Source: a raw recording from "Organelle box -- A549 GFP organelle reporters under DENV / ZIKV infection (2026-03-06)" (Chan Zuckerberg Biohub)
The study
Live A549 human lung adenocarcinoma cells, each well carrying one GFP-tagged organelle marker (six markers in all), were imaged in 3D every 6 h on a spinning-disk confocal. There were two uninfected wells, one Dengue-infected well and one Zika-infected well per marker.

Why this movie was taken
It is one of 8 Zika fields for this marker, all from well D4; the collection also has 9 Dengue fields (C4) and 17 uninfected fields (A4, B4) for comparison. Nobody chose it for what it shows, and it may be uneventful. Left: GFP-tagged ATG101, a marker for autophagosome formation sites (maximum projection that may miss part of the cell depth; gamma 0.7, brightest parts can saturate). Right: label-free phase, one plane of a volume reconstructed from brightfield. Scale 0.353 µm per pixel. Only 4 frames, at 0, 6, 12 and 18 h after the first; filming began a few hours after virus was added, dose not given. Nothing reports which cells are infected. Cells can move, divide or detach unseen between frames. Contrast is fixed; bleaching, drift and focus are uncorrected. Fields of one well may overlap and are not independent replicates.

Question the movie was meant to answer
Do the ATG101 signal, cell shape or cell number change over 18 h in a Zika-virus-treated well, and if so, how does this compare with the uninfected and Dengue fields?

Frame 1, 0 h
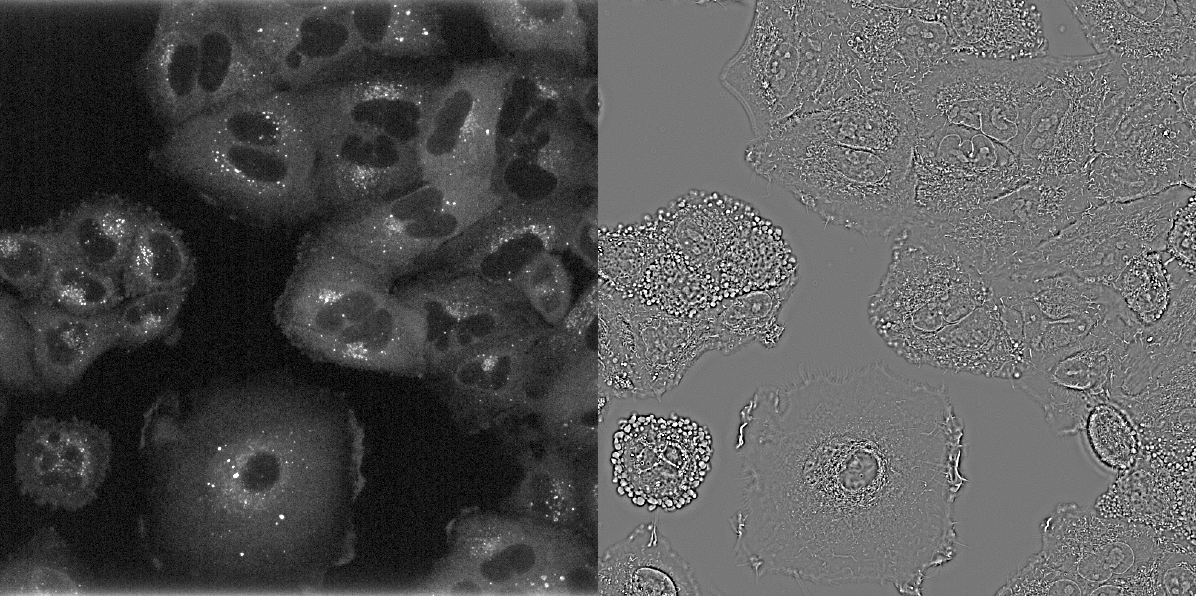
These A549 lung adenocarcinoma cells carry GFP-tagged ATG101, a partner of ATG13 in the ULK1 complex that starts autophagy. In well-fed cells, mTORC1 restrains this complex and most ATG101 is diffuse in the cytosol. When starvation or stress lifts that restraint, the complex gathers for minutes on ER-associated sites where autophagosomes form. Zika replicates on remodelled ER membranes, and in fetal neural stem cells its NS4A and NS4B proteins dampen Akt-mTOR signalling and raise autophagy, although findings differ between cell types [PMC8538649]. Infection could plausibly change the number or placement of ATG101 sites.

At this first time point most cells sit in spread epithelial islands, with ATG101 diffuse in the cytoplasm and largely excluded from the nuclei. Many also hold bright puncta, often clustered beside the nucleus. Some may be initiation sites, but tight juxtanuclear clusters could also be lysosomal or autofluorescent granules. One very large, flat cell ruffles at its edges. An isolated compact cell, part of a small island, the border of the main island and a compact cell within the sheet are studded with bleb-like beads. That suggests stress or incomplete spreading, and uninfected wells show the same beading at this time, so it need not reflect Zika. A smooth rounded cell at the sheet edge carries little ATG101 signal, so expression or height varies between cells. Frames 6 h apart cannot follow individual initiation events.

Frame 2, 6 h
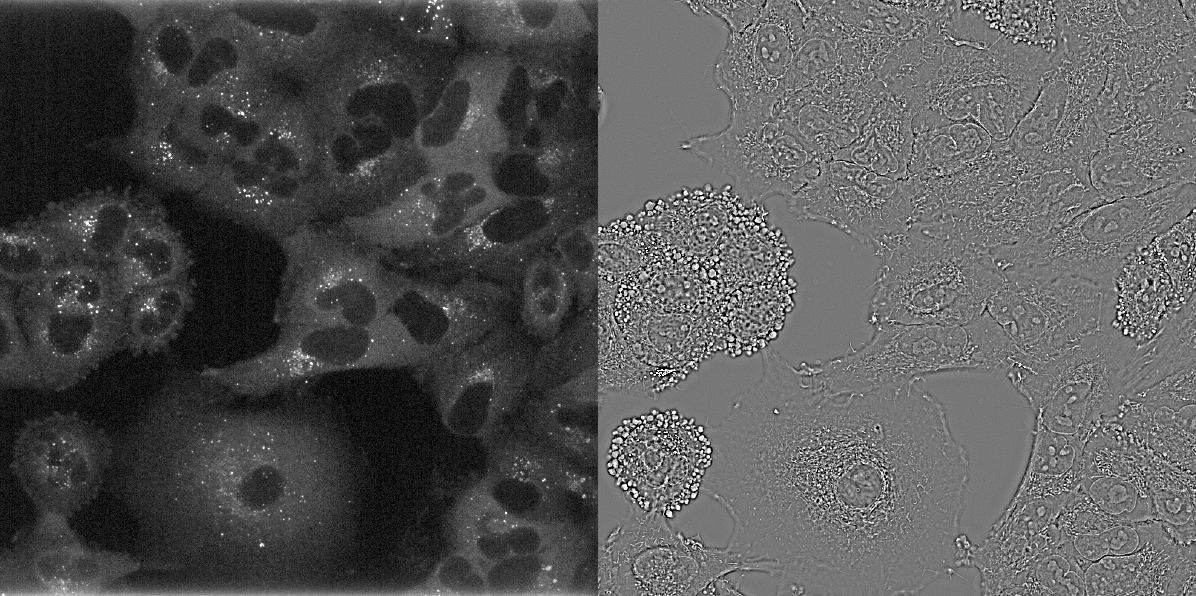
The cells mainly remodel their edges over these 6 h, while ATG101 shows no clear field-wide shift: puncta stay near 12 to 13 per 1000 µm² of cell-covered area. Two neighbouring cells at the beaded border of the main island are now smooth, and one extends a tapered protrusion. The giant flat cell has traded its ruffles for a broad thin lamella. These changes probably reflect actin-driven spreading and suggest that surface beading can reverse. The small island does the opposite: beads now cover parts that were flat and its outline rounds up. The isolated beaded cell persists, as does the compact beaded cell within the sheet. The smooth rounded cell at the sheet edge is no longer there, and a flat cell with similarly weak ATG101 now lies close to its place, so it may have spread. These opposite courses within one well argue against a uniform response to Zika, though uneven infection remains possible.

ATG101 stays largely diffuse, with juxtanuclear clusters still present; each of the two smoothed cells keeps its own on the far side of its nucleus. Initiation sites usually last minutes, so such clusters either form repeatedly there or, more probably, mark a longer-lived compartment. No cell death is evident.

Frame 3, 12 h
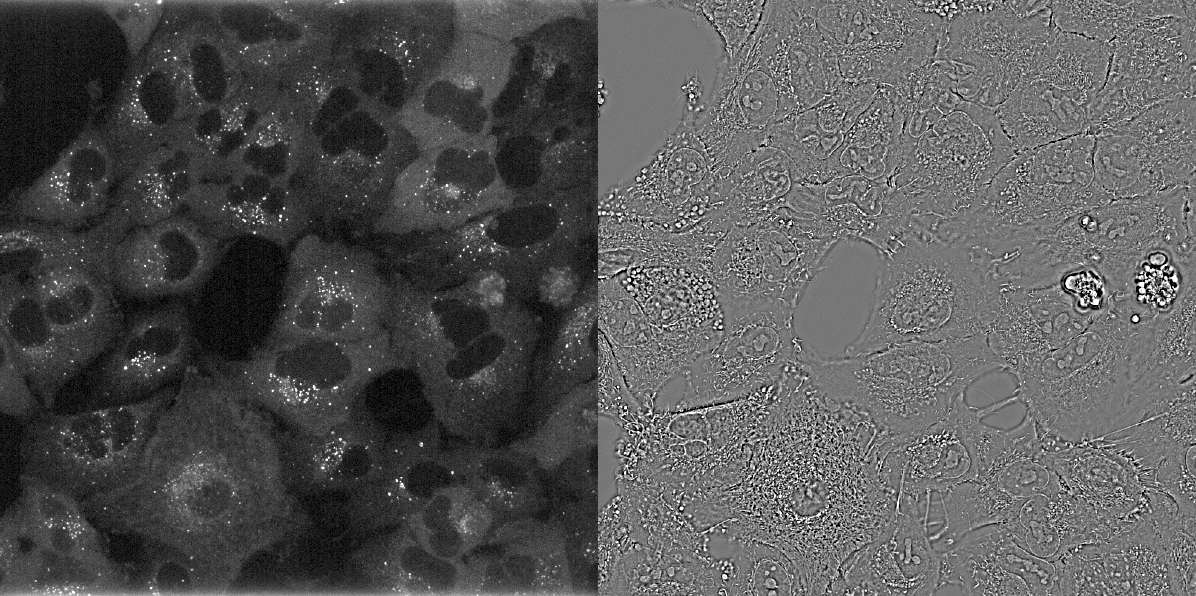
The epithelium is closing its gaps, with cell cover rising from about 87% to 95%. The beaded island has largely flattened and joined its neighbours, although one of its cells still carries beads. The isolated beaded cell has probably flattened too: a spread cell beside its old place has the same lobed nucleus laced with ATG101 puncta. Spreading, migration and perhaps unseen divisions would all fill this space. Here beading is a reversible surface state for most cells. The giant cell has lost its broad lamella and is now angular and hemmed in, with a more granular cytoplasm.

Not every beaded cell recovers. The compact beaded cell that sat on the sheet at 6 h is gone, and two refractile bodies with hazy fluorescence lie near its place. They are probably its remnants or those of others, giving the first likely sign of death, though its cause is unknown. Beading may therefore precede either spreading or death.

ATG101 puncta have become denser, from about 13 to 17 per 1000 µm² of cell-covered area, while the diffuse signal hardly changes. This could reflect more initiation or growth of a longer-lived compartment. Puncta also look sharper, so focus may contribute, and uninfected fields show a smaller rise over the same interval.

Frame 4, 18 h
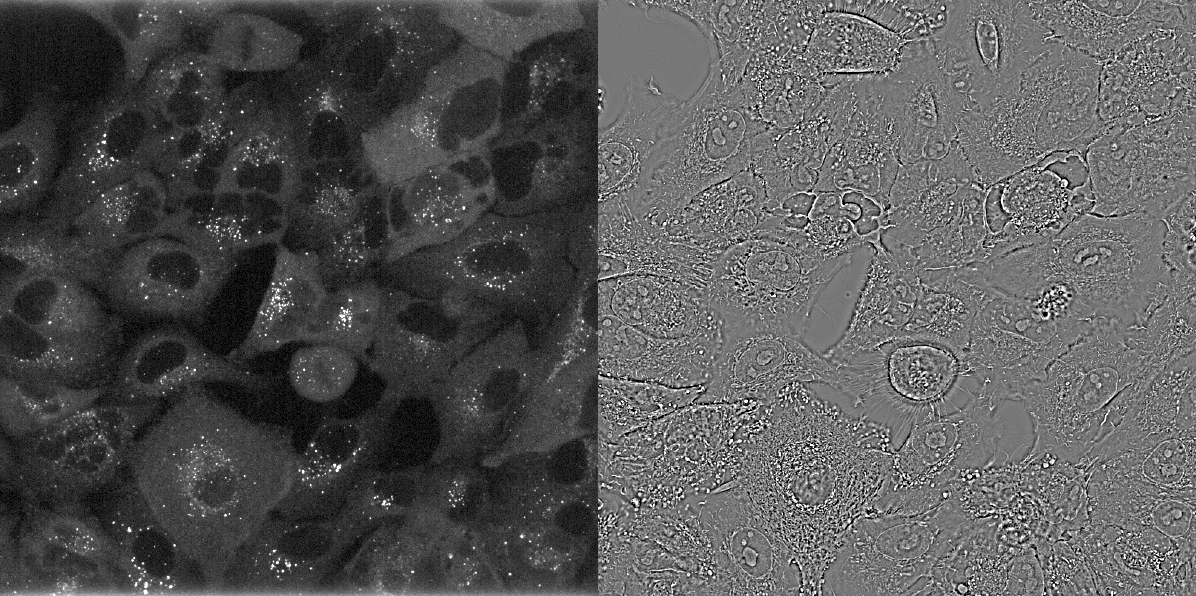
The epithelium is still dividing and rearranging. One cell beside the remaining gap has rounded up, anchored by radial retraction fibres, with ATG101 diffuse across its interior, no sharply bounded nucleus and puncta scattered instead of clustered. This fits mitosis after nuclear envelope breakdown. It lies where the lower of the two smoothed cells stood, so it is probably that cell. A second cell, lens-shaped with fibres and a faint central bar that excludes ATG101, is probably at metaphase and has almost no puncta. In other cells ATG13 and WIPI2 puncta show that autophagosome formation is repressed in mitosis [PMC7138195], so the puncta left in the rounded cell are probably a longer-lived compartment, not new initiation sites. Neighbours narrow the central gap while space opens around the rounded cell. One refractile remnant has gone and the other is smaller, through detachment or perhaps engulfment.

Two cells are now flanked by clear, sharply bounded lobes with far less ATG101 than their cytoplasm but more than bare gaps. These may be vacuoles, fluid-filled blebs or pockets between cells. Zika causes ER-derived vacuoles in other cell types [PMC6971992], but the link here is only a guess.

Juxtanuclear ATG101 clusters persist in most interphase cells, and puncta density stays near 17 per 1000 µm², so the rise seen by 12 h holds without growing. Nothing in this field alone assigns it to Zika.

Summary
ATG101 works with ATG13 in the ULK1 complex, which mTORC1 restrains in fed cells and which gathers at ER-associated sites when autophagy starts. Throughout the movie these A549 cells keep most ATG101 diffuse in the cytoplasm and out of interphase nuclei, with puncta often clustered beside the nucleus. Puncta become denser between 6 and 12 h and then hold.

The larger change is in the epithelium. At 0 h the cells form islands with open space between them, some with bead-studded surfaces. By 6 h two beaded border cells have smoothed while the small island has become more beaded. By 12 h that island has largely flattened, the isolated beaded cell has probably spread, and two refractile remnants lie near the place of a compact beaded cell, suggesting limited death. At 18 h one cell is rounded and probably mitotic, another is probably at metaphase, one remnant is left, and clear lobes flank two cells. The giant flat cell persists, losing its broad lamella between 6 and 12 h.

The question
The movie and a few comparison fields answer it partly. Cell shape clearly changes: beads mostly disappear and cells spread (6 to 12 h), and clear lobes appear (18 h). Cell cover rises from about 79% to over 95%, probably with more cells, although division and migration into the field cannot be separated. Two Dengue and two uninfected fields also fill in (62 to 78% and 69 to 90%; 58 to 77% and 63 to 86%), and uninfected cells show beading that later flattens, so neither needs Zika.

Puncta rise from about 12 to 17 per 1000 µm² of cell area here and from 12 to 20 in another Zika field. They rise from 12 to 16 and 15 to 17 in the Dengue fields, and end near where they began in the uninfected ones (about 14 and 13). Typical cell signal drifts little here. A virus-associated rise in puncta is therefore possible but not shown: the Zika fields are also the most crowded, puncta sharpen over time, few fields were compared, fields of one well are not independent, and infected cells are unmarked.

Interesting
1. *Surface beading with two outcomes.* Most beaded cells flatten by 12 h, but one compact beaded cell gives way to refractile remnants. Beads may be blebs of incompletely spread or stressed cells. I am fairly sure the island recovers and that beading is not specific to Zika, less sure of its cause. Imaging every few minutes with a membrane dye, with and without a myosin II inhibitor, would test this.

2. *Lasting ATG101 clusters.* Clusters sit beside nuclei at every time point, and scattered puncta remain in a probably mitotic cell, a stage when autophagosome formation is repressed in other cells [PMC7138195]. They may mark a lysosomal or Golgi-adjacent compartment more than new initiation. Confidence is moderate for their persistence and low for their identity. Co-imaging with LC3, WIPI2 and LAMP1, with untagged cells as an autofluorescence control, would separate these.

3. *Clear lobes at 18 h.* The spaces poor in ATG101 could be vacuoles, blebs or pockets between cells. Similar sharp-edged lobes flank cells in another Zika field at 18 h and were not seen around cells in the two uninfected fields at that time, but the numbers are tiny. A Zika link is a guess. An ER and membrane marker, followed by staining for viral envelope or NS proteins, would show where they lie and whether those cells are infected.

